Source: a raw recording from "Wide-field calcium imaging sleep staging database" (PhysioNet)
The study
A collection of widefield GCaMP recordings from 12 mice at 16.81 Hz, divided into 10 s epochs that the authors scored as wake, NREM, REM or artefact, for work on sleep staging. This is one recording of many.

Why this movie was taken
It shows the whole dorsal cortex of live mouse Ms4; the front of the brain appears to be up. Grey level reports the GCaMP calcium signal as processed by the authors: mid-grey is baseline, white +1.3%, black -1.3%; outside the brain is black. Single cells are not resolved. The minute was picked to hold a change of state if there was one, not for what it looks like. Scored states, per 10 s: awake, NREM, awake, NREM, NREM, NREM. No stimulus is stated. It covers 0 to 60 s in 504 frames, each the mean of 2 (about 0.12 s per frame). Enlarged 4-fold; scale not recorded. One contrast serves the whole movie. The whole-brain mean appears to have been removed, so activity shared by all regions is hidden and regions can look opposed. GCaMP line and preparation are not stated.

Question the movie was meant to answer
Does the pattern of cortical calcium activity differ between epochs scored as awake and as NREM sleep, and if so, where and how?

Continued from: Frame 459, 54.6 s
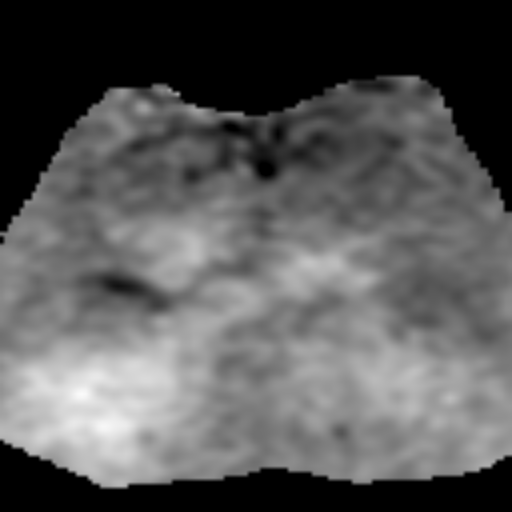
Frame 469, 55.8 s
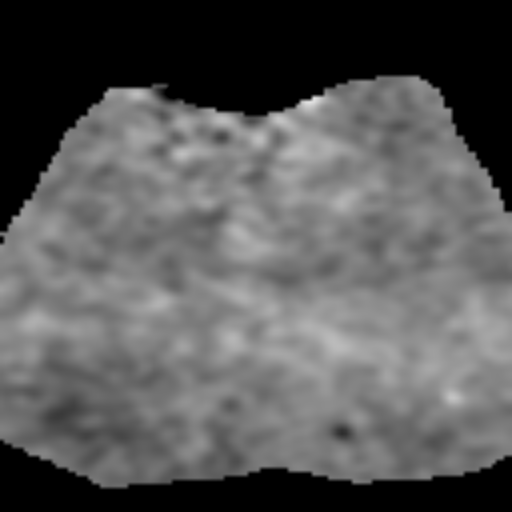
The NREM cortex produces a third visual rise, more evenly shared between hemispheres, before its regional contrast collapses. The left-dominated surge falls from about 1% at 54.8 s to 0.3% at 55.2 s without reaching the mean, then partly recovers. Right visual cortex meanwhile climbs from 54.9 s, so by 55.3 to 55.5 s both sides are high, the right slightly more, with the left focus nearer the midline. By 55.6 s the left excess has vanished, leaving a weak right posterior band, and left visual cortex is low at 55.8 s.

Peaks roughly 0.6 to 0.8 s apart fit slow alternation of active and silent periods, probably paced by thalamocortical loops, with callosal links sharing each unequally. The shallow dip before this one means it could also be the same active period shifting its weight from left to right. The left low could be the following silent period, as after the burst near 37 s. The central limb or motor patches fade, and the frontal low lifts by 55.8 s, though a rise shared everywhere would be hidden.

The left parietal streak fades gradually, while frontal midline spots keep shifting, still suggesting vessels or motion.

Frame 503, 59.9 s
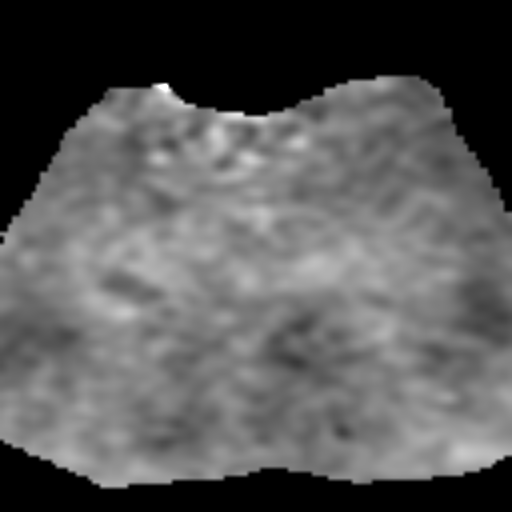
The NREM cortex produces two more visual rises, one weak and shared, one strong and mainly left, then leaves its relative activity in paired somatosensory and parietal areas. Both visual areas rise by about 0.3% at 56.2 to 56.3 s; left visual cortex is then 0.4% low at 56.5 to 56.7 s, strongly high by 57.1 s and mildly low by 57.9 s. These smooth swings fit neurons alternating between silent and brief active periods, unequally shared across the callosum. Peaks from 54.0 to 57.1 s lie 0.6 to 0.9 s apart, a short run of near-regular alternation that then stops; earlier visual rises showed no such rhythm.

The paired lateral excess at 57.9 s was already present at 56.5 s, so a forward wave is not established. It narrows by 58.6 s to curved streaks, the left one partly dark by 59.9 s, suggesting vessels or motion. Lateral lows then return on both sides.

Over this minute both slow layouts and brief visual rises occur under both labels. Visual rises were weak for most of the first awake epoch but clear at 20.5, 21.7 and 24.2 s, also scored awake, so they do not mark NREM here.

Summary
Cortical areas are coupled through thalamic loops and callosal fibres, while brainstem and basal forebrain modulators set how far they act together. With the shared signal removed, this movie shows only how activity is divided between regions. In the first awake epoch, the balance moved from frontal midline (0 s) to paired somatosensory and parietal cortex (0.7 to 2 s) and kept shifting. From about 6 s visual cortex climbed into a posterior excess, which carried brief bouts (17.4, 17.8 and 18.8 s) and persisted, with further visual bouts (20.5, 21.7 and 24.2 s), into the second awake epoch. Near 25 s the layout reversed within about a second, perhaps with a brief arousal. In later NREM, visual cortex gave pulses of about half a second (36.6, 40.3, 42.7, 47.4, 51.5 and 54.0 to 57.1 s), often opposed to frontal cortex, and slower paired layouts alternated with low contrast (49.9 s). Vessels or motion probably contributed along the midline and at fixed streaks and spots.

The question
In this processed signal the movie does not separate epochs scored awake from those scored NREM. The slower layouts occur under both labels: the frontal midline excess at 0 s (awake) and at 35.8 and 49.9 s (NREM), posterior bands at 2 and 22 to 25 s (awake) and at 18.8 s (NREM). No scored boundary brings an abrupt, lasting switch; the one abrupt switch, near 25 s, lies inside an awake epoch. Subsecond visual activity does not separate them either. Its left-sided fluctuation was about 0.10% in the first awake epoch, 0.16% in the second, and 0.16 to 0.21% in the NREM epochs. In another recording of this mouse it was as strong or stronger in awake epochs (up to 0.27%) as in NREM (0.20%), and in a third it was equal in the NREM epoch and the awake epoch after it. In other mice, slow waves also occur during resting wakefulness (PMC5401891). This is one minute, and removing the mean would hide globally synchronous slow waves, the most expected NREM sign.

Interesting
1. Some visual pulses are nearly equal in the two hemispheres (21.7, 24.2 and 42.7 s); others are mainly left (36.6, 40.3, 47.4, 54.8 and 57.1 s), and left visual cortex is often low afterward. These could be local active and silent periods incompletely shared across the callosum, which human slow waves need to cross hemispheres normally (PMC7363462). Confidence is moderate that they are neuronal, low for the mechanism. Test with bilateral electrodes during imaging, and with callosal silencing.

2. Relative activity passes from frontal to lateral somatosensory to left visual cortex at 39.1 to 40.3 s, but a paired frontal rise follows at 40.6 s. Over the minute, right motor and left visual cortex mainly oppose each other with no consistent lead, so alternation, exaggerated by removing the mean, fits better than regular travelling waves. Confidence is low. Test with phase maps on data retaining the global signal, across many events.

3. Posterior dominance begins about 4 s before the 10 s boundary and outlasts the 20 s boundary, ending near 25 s, while the frontal midline is low from 5.5 to 25 s and then high. The mouse may have drowsed early and woken near 25 s, so 10 s labels could mix states; blood volume, which rises in NREM and returns to baseline quickly on waking (PMC7758068), could explain the midline. Confidence is low, since motion also appears near 25 s. Test with EEG, EMG and pupil recordings, finer scoring and haemodynamic correction.

